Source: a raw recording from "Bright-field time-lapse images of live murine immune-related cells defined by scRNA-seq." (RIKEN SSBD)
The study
The depositors filmed single live mouse cells, then isolated each with an automated cell picker and assigned its type by single-cell RNA sequencing. One set covers three cell lines (T cell, leukemia, hematopoietic progenitor); the other covers primary blood CD4+ T, CD8+ T and B cells.

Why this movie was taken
It is one of many recordings in a collection linking label-free movies to sequencing-defined cell type, and was not chosen for a particular event. It shows one cell of the leukemia line, apparently imaged in a mixture of the three lines (inferred from the file name). Greyscale transmitted light, Nikon Ti2-E inverted microscope, 20x objective, one focal plane; there is no fluorescent marker, and brightness depends on optics and focus. 30 frames, 1 min apart, 0 to 29 min. Field 32 x 32 µm, enlarged 4x to 0.08 µm per pixel, so fine detail is limited; fixed contrast, no frames dropped or averaged. The crop appears re-centred on the cell in each frame, so travel cannot be measured. No treatment, stimulus or control is recorded; medium, temperature and substrate are unknown.

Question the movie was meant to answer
What do the outline, size and internal bright-field texture of this cell look like over 29 minutes, and do they change?

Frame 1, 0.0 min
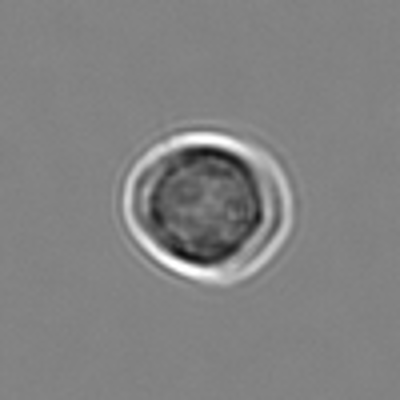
This is a single mouse leukemia-line cell, of blood lineage; the line is not named, but many such lines grow unattached or only weakly attached in culture. In such cells a large nucleus usually fills much of the volume, wrapped in a thin layer of cytoplasm containing mitochondria and vesicles. An actomyosin cortex under the plasma membrane keeps the cell rounded, and local changes in cortical tension, membrane attachment or actin assembly let it push out blebs or lamellae. With no marker, contrast comes from refractive index and focus, so the recording tests whether shape, size and texture alone show a steady or changing cell over 29 minutes.

At the start the cell is compact and intact, about 12–13.5 µm across including its bright edge, with no division furrow and no fragmentation. Its dense, granular body, about 9 µm wide, probably combines the nucleus and crowded cytoplasm, but the nuclear envelope cannot be traced with confidence. On two opposite flanks the cell extends smooth, organelle-poor crescents beyond this body, and one gives the outline a blunt corner. These are probably broad, shallow blebs or thin lamellae. They set the outer edge about 2.2–2.4 µm from the dense body's rim, against 1.0–1.2 µm on the flanks between them, so an ordinary defocus fringe is unlikely to explain them alone. Whether the crescents move will help decide; one frame cannot establish viability or cell-cycle stage.

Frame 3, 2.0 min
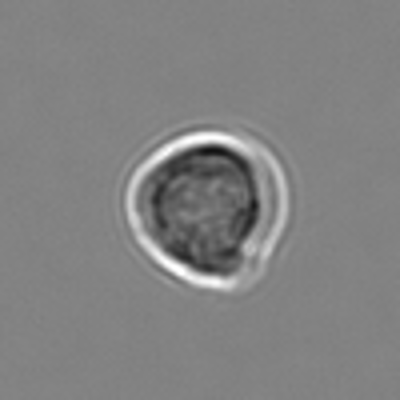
The cell is actively remodelling its edge and pushing its granular contents into a new lobe at one end of the larger clear crescent. At 1 min the dense body's dark border opens there and the nearby outline turns faint and uneven. By 2 min granular material fills a blunt lobe, separated from the persisting crescent by a small notch. Overall size barely changes, so this looks like redistribution rather than swelling.

A likely cause is local weakening of the cortex or its membrane attachment, letting contraction elsewhere drive cytoplasm outward; in other cells, blebs expand within tens of seconds. Local actin assembly could also push out such a lobe, and without a marker the two cannot be separated. Some rolling of the cell may contribute.

The opposite crescent also loses its clear inner band as darker texture comes closer to the edge. The two flanks changing differently while the far edge stays similarly sharp supports real protrusions over defocus alone. The nucleus still cannot be traced.

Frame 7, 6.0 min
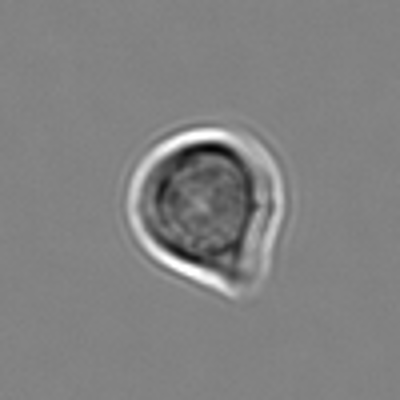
The cell withdraws its first lobe and then draws the same end into a tapered, tail-like point, so this edge is repeatedly remodelled. The notch smooths by 3 min and the lobe is largely absorbed into a rounder outline by 4 min. A corner extends from 5 min, and by 6 min its flanks are straight to slightly concave.

The brief blunt lobe fits a bleb resealed by cortical actomyosin, though rolling could contribute. The concave taper fits pressure-driven bulging less well; it suggests tension, perhaps from a point attachment or a contractile, uropod-like rear. Re-centring hides travel, so the tip cannot be called front or rear.

A rounded body about 7–8 µm across, now outlined more clearly, is probably the nucleus; it stays out of the tip, as expected if softer cytoplasm fills narrow extensions. The larger crescent holds its mid-flank width, about 2.3–2.4 µm from the dense body's rim to the outer edge, and widens only where it meets the taper. That constancy favours a thin lamella over a short-lived bleb. The opposite clear band returns by 5 min, so its earlier loss was temporary.

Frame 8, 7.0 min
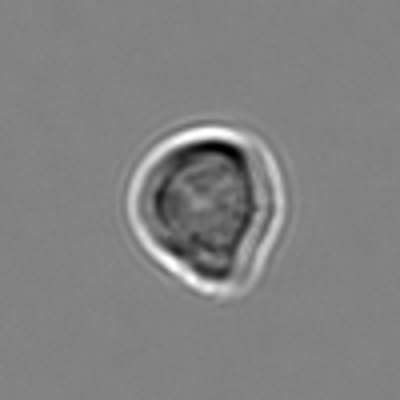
The cell relaxes its tail-like point within a minute and refills that end with cytoplasm, turning the sharp tip into a blunt, rounded end while overall length hardly changes. The dense body, which narrowed to a thin wedge there at 6 min, now reaches the end as a broader lobe with a dark rim and a clear pocket, possibly vesicles or organelle-poor cytoplasm. Such quick rounding suggests that local tension fell, through release of a weak attachment or a drop in contraction, and that internal pressure pushed cytoplasm in. Some rolling or a focus shift could add to the change.

The clear crescent now runs as a more even band along its flank to the blunt end, which further supports a persistent lamella. The dense body keeps a small point facing it, perhaps a fold or local tether. The presumed nucleus loses its clear round outline on the side facing the lobe, so its identification remains tentative.

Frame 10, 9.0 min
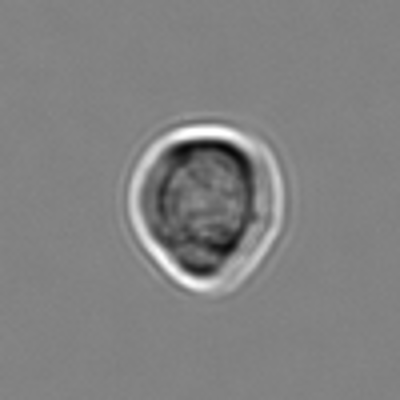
The cell keeps its blunt end and rounds up around it, going from a lopsided outline to a more symmetric egg shape with almost no change in overall size. The indented flank beside the clear crescent straightens by 9 min, as expected if cortical tension and internal pressure even out after the taper relaxed.

The blunt end also moves about 20° around the outline, away from its earlier place next to the crescent. The granular contents and the crescent's far end shift the same way by about 6–11°, so the cell probably pivots slightly in the focal plane. Rotation therefore explains part of the new symmetry, and reshaping of the edge the rest.

The cytoplasm-filled lobe persists for at least two minutes. A dark, curved boundary now separates it more clearly from the rounded body, which is again about 7–8 µm across. This strengthens the case that the body is the nucleus and the lobe is cytoplasm pressed against it, though the envelope is still not resolved.

The crescent also persists, but its inner dark line fades, perhaps as the lamella changes thickness or tilt; a focus change could do the same. The small point on the dense body stays opposite a shoulder in the outline throughout, so it is probably a real fold or attachment, not a passing fringe.

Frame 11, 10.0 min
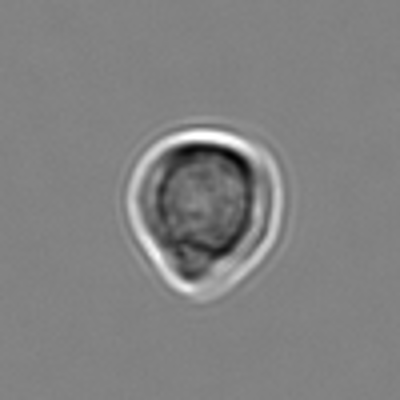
The cell begins drawing the same end into a blunt taper again, reversing part of the rounding seen at 9 min. The flank opposite the large clear crescent straightens toward the tip, and the granular lobe narrows from about 4 to 3 µm while overall size barely changes. Renewed cortical contraction or pull on a weak attachment could squeeze cytoplasm out of this end. The whole cell turns a further 6–7° in the focal plane and carries the tip with it, but such a turn cannot narrow the lobe; only a tilt out of the plane could imitate that.

The rounded body, still about 7–8 µm across, now has a nearly continuous dark rim that separates it sharply from the lobe. Its steady size and exclusion from the changing tip further support a nucleus, though better focus may contribute to the sharper rim.

The crescent persists and its inner dark line returns, so the earlier fading was reversible. The small point on the dense body has vanished, together with the shoulder in the outline opposite it. Both had lasted about five minutes, so they were probably a temporary fold or tether that has now flattened or let go.

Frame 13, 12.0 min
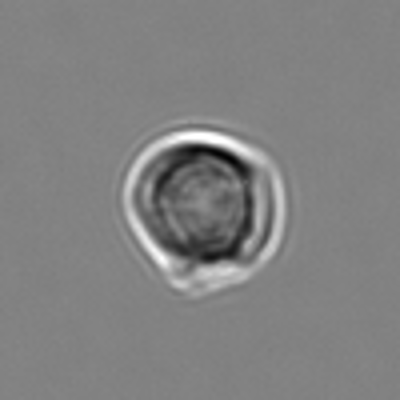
The cell empties granular cytoplasm from the tapered end and leaves a thin, organelle-poor fringe there. The lobe shrinks to a small wedge by 11 min, and by 12 min only a faint strand enters a pale zone about 2–2.5 µm deep. Because the outer tip stays roughly in place while the contents withdraw, this looks less like whole-end retraction than cortical contraction or pressure pushing the contents back and leaving a flattened lamella or ruffle. A lamella spreading from the neighbouring crescent could look similar, and rolling could carry the lobe beneath the dense body.

The cell stays nearly the same length and becomes slightly broader, favouring redistribution over volume loss. The crescent persists, now meeting the fringe at a corner, so this side probably has several thin folds.

The sharp boundary between the rounded body and lobe breaks up by 11 min, so it was weaker evidence for a nuclear edge than I suggested. The body remains a plausible nucleus.

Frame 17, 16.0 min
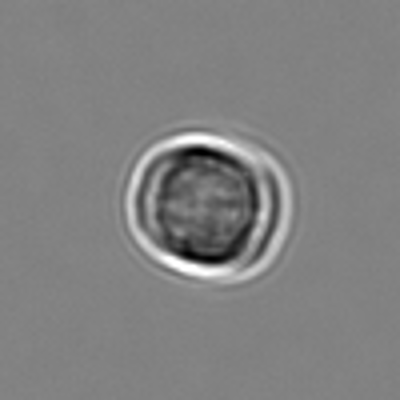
The cell finishes withdrawing its tapered end and settles into a rounded outline. Most of the thin fringe disappears between 12 and 13 min, and by 14 min that end has a smooth, sharp edge close against the dense body, with little further change there to 16 min. By 16 min the cell has shortened by about 1.3 µm along this axis and widened slightly, while its projected area has fallen by only about 3%. This fits membrane and cytoplasm being taken back under cortical tension rather than clear volume loss. Release of a weak attachment could do the same, and rolling could hide a remaining fold.

The fringe outlasted its granular contents by only a minute or two, so it was probably a late stage of retraction, with contents leaving before the membrane, rather than a new lamella spreading.

The larger crescent persists, and by 16 min the opposite one forms a more even clear band. Both are thus more stable than the remodelled end, although focus may sharpen them. The presumed nucleus loses its round inner outline as the texture becomes patchier, so its boundary remains uncertain.

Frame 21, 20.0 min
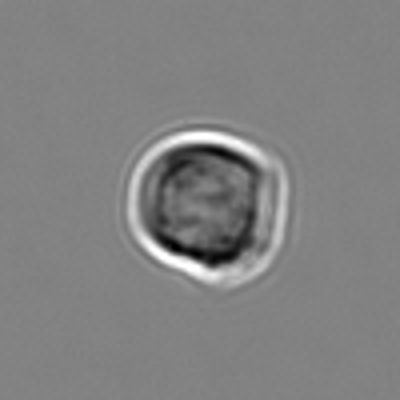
The cell ends its quiet spell and starts remodelling its edge again, mainly at one end of the larger crescent. A slight corner appears at the crescent's other end of the cell body at 18 min and is smoothed within a minute. The main change begins at 19 min, when the edge turns uneven. By 20 min the cell margin there is indented, the dense body forms a small point behind it, and fine mottled texture enters the adjoining part of the crescent.

Local cortical contraction probably pulls the margin inward while membrane folds up, or some cytoplasm is squeezed, into the neighbouring thin region. An actin-driven ruffle or slight rolling could look similar. Overall size hardly changes, arguing against swelling or shrinkage.

The larger crescent's outer edge also flattens and its dark inner band breaks up, while the opposite clear band dims. The crescents persist but are less stable than I suggested at 16 min. The presumed nuclear outline is rounder at 18 min, then more angular, so it remains unconfirmed.

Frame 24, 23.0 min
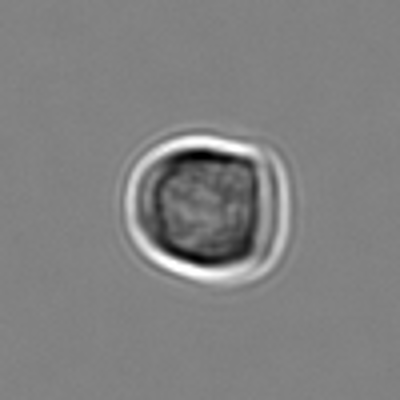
The cell smooths the disturbed edge and rebuilds the larger crescent as a clear, even band. At 21 min the remodelling is still spreading: mottled, beaded texture runs further along the crescent, and a sharper notch forms at its opposite end. By 22 min most of the mottling is gone and the indented margin has straightened. By 23 min the crescent's inner dark band is continuous again, while the notch remains as a shallow shoulder.

Such rapid clearing fits temporary membrane folds or an actin ruffle flattening out better than a lasting flow of organelles into the crescent. Slight rolling or refocusing could sharpen the band too.

The dense body loses its small point and takes on a nearly straight face against the crescent, perhaps because a cortical or cytoskeletal boundary keeps organelles out of this thin region. The crescent therefore recovers its form after disturbance, making it more resilient than I implied at 20 min. Overall size changes little, and the nucleus remains unresolved within the granular body.

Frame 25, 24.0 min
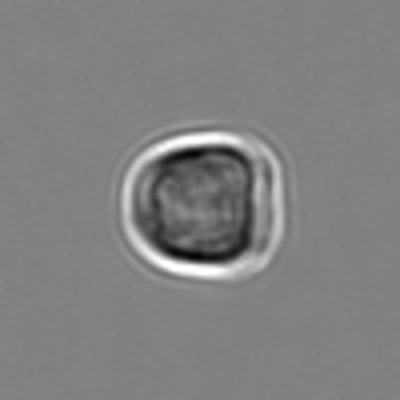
The cell erases the last shoulder from its recent remodelling while reshaping the larger crescent again. The outline now runs smoothly from the cell body into the crescent where the notch had been, and the adjoining corner of the dense body rounds off. Cortical tension evening out, or release of a small fold or tether, could smooth both together; slight rolling could as well.

The crescent keeps its width, about 2.5–3 µm, but its outer margin flattens and a blunt corner forms at the end away from the old notch. Its inner dark band fades in the middle and survives mainly near the two ends, perhaps because the thin region changes thickness or tilt. The recovery I described at 23 min was therefore brief: the crescent persists while its internal form fluctuates.

The dense body keeps its straight face against the crescent, and the opposite clear band remains. Overall size is unchanged, and the nucleus is still unresolved.

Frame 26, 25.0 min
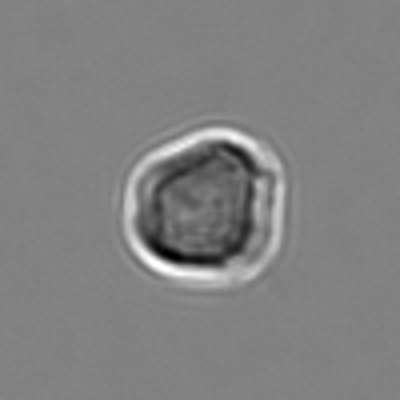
The cell abruptly loses its smooth, egg-like outline and becomes angular. The flank between the opposite clear band and the old-notch end flattens and dips slightly inward, while the neighbouring part of the margin bulges into a blunt peak. Uneven cortical contraction, drawing in one stretch while pressure pushes out the next, would explain this pairing; rolling could also contribute, since several sides change together.

The dense body pulls away from the flattened flank and becomes roughly five-sided, leaving a grey, organelle-poor zone that continues the opposite clear band. This thin cytoplasm therefore now reaches further around the cell.

At the old-notch end, the dense body sends a short dark point across the larger crescent almost to its outer margin, perhaps a fold or a strand of cytoplasm. The smoothing at 24 min was thus only a pause in remodelling there. The crescent persists but broadens toward its other end. The cell lengthens by under 1 µm across the crescent axis, so swelling is not clearly shown.

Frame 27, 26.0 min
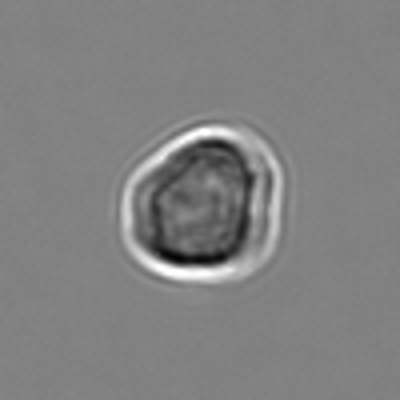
The cell takes back the dark point it had sent across the larger crescent but stays angular, so this fine structure changes faster than the overall shape. Only a small bump remains on the dense body's face, and the crescent's inner dark band is again nearly continuous along the flank. Such a short-lived link fits a membrane fold or thin cytoplasmic strand that flattened or was pulled back; a slight tilt of the cell could also have hidden it.

The crescent's far corner rounds off while its clear zone reaches further around the old-notch end, as if thin cytoplasm were redistributed along this margin. The dense body rounds within the neighbouring peak, probably as tension there evens out.

The opposite flank remains flattened beside its grey, organelle-poor zone. That asymmetry has thus lasted at least a minute, longer than the strand, and suggests sustained local cortical tension, though a rolled orientation would also fit. Overall size is unchanged, and the nucleus is still unresolved.

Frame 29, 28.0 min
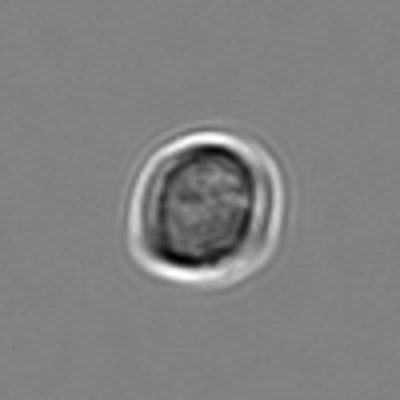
The cell loses its angular shape and returns to a rounded oval, so the flattening was a temporary distortion lasting only a few minutes. The indented flank straightens by 27 min and bows outward by 28 min, while the shoulder beside the opposite clear band is drawn in, leaving a blunt corner at that band's other end. Rounding comes with a modest contraction of the outline: projected area falls by about 5% from 26 to 28 min, to roughly 12.4 µm in both directions. Cortical tension evening out around the cell could draw in the corners and make it slightly taller; rolling could also reduce the projection, so volume loss is not shown.

The dense body changes from five-sided to oval, and the grey zone becomes an even, narrow band. Its bump facing the larger crescent disappears. At 27 min a pale gap interrupts the dark rim there; by 28 min the rim has partly closed, with pale streaks just inside, perhaps a vesicle, fold or organelle-poor pocket.

The crescent keeps its inner band, but the dense body's edge becomes stepped at its far end, so small-scale remodelling continues there. The nucleus remains unresolved.

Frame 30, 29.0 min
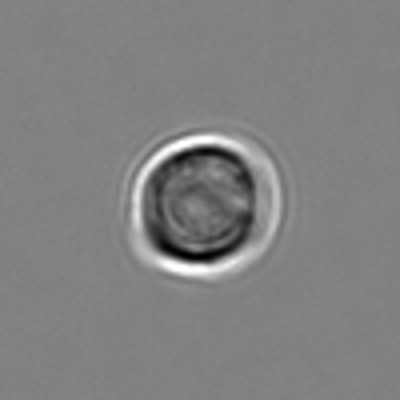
The cell ends the recording by rounding up further and spreading its granular contents into the opposite clear band, which nearly fills with dark texture. The dense body changes from a tall oval to almost circular, about 9 µm across, while the cell shortens by about 0.6 µm and its projected area falls by another 7% in one minute. The blunt corner beside that band fades and the stepped edge near the larger crescent's far end smooths. Evening cortical tension could draw in both margins and redistribute cytoplasm, but rolling could also bring the body over the band.

The larger crescent persists but narrows, from about 2.3 to 2.0 µm between the dense rim and the outer edge, and loses its inner dark band; the opposite band narrows by a similar amount. The edge on the flanks between them keeps its sharpness, so a focus shift of the whole cell is unlikely to explain this. A curved boundary inside the dense body now outlines a rounder region about 6–7 µm wide, perhaps the nucleus; its concentric lines could be focus fringes, so it remains unconfirmed. The pale spot by the crescent persists, favouring a vesicle or pocket over a passing fold.

Until about 28 min the cell stayed within roughly 5% of its starting projected area, then ended about 9% below it, without visible division or fragmentation, while its edge and texture repeatedly changed and recovered. This fits an active cortex, though label-free images cannot prove the mechanism; a smaller projection does not by itself mean less volume.

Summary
This blood-lineage leukemia cell probably keeps its shape through a balance between actomyosin cortical tension, internal pressure and weak attachment, so local changes can reshape its edge quickly. A dense granular body, about 9 µm wide, is flanked by organelle-poor crescents. From 1–2 min the cell pushed granular contents into a blunt lobe, absorbed it by about 4 min, and drew that end into a taper by 6 min. It blunted at 7 min, and from 7 to 10 min the end shifted about 30° around the outline, away from the crescent, partly because the whole cell turned slightly. It tapered again at 10 min, emptied by 12 min and withdrew by 14 min. After a quieter spell to about 18 min, remodelling resumed at 19–22 min, and the crescent briefly cleared at 23 min. The cell turned angular at 25–26 min, then rounded and drew in its outline by 28–29 min. The larger crescent persisted while its inner bands came and went. Bleb growth within tens of seconds, followed by cortical rebuilding and retraction, is known from other cells (PMC9337749). Cortical contraction and release explain these changes best, but tilting of the cell and focus remain alternatives, and no marker identifies the forces.

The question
The movie answers this partly. The outline clearly changes and recovers: oval with a blunt corner at 0 min, tapered at 6 and 10 min, rounded at 16 min, angular at 25 min and nearly circular at 29 min. Outer size, including the bright edge, stays near 12–14 µm, and projected area stays within about 5% of its starting value until 28 min. It falls by roughly 5% from 26 to 28 min and another 7% by 29 min, ending about 9% below the start; this does not establish volume loss. Texture changes from patchy (0, 16 min) to concentric (29 min), and the granular pattern loses much of its resemblance to itself within about four to eight minutes. Focus and tilting limit its meaning. There is no visible division or fragmentation; nucleus, viability and cell type cannot be settled.

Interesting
1. The larger crescent stays on the same flank in all 30 frames and holds a width of about 2.3–2.6 µm in mid-flank until the last minute, about twice the edge spacing of the flanks between the crescents. The cell turns no more than about 20° either way in the focal plane. This could mean lasting polarity or a weakly attached lamella, and argues against sustained free spinning, though not against tilting. Confidence is moderate; z-stacks with membrane and F-actin labels, plus uncropped tracks, could test it.

2. Edge changes often begin where the crescent meets the cell body: the first lobe and taper and the disturbance at 19–20 min at one end, and the notch at 21 min and dark point at 25 min at the other. The second taper, however, sat farther from the crescent, so the site is not fixed. These junctions may be sites of weak cortex or high contractility. Confidence is low to moderate in one cell; imaging actin, myosin and membrane, with and without myosin or Arp2/3 inhibition, could separate blebs from ruffles.

3. The cell's projected outline shrinks during final rounding while concentric lines appear inside and both flanking bands narrow. It may be becoming taller, losing volume or tilting; early mitotic rounding is only speculation, since that also involves osmotic swelling (PMC7423972) and the recording ends here. Confidence is good for the smaller outline and low for its cause. Volume imaging with a DNA label and longer filming would help.

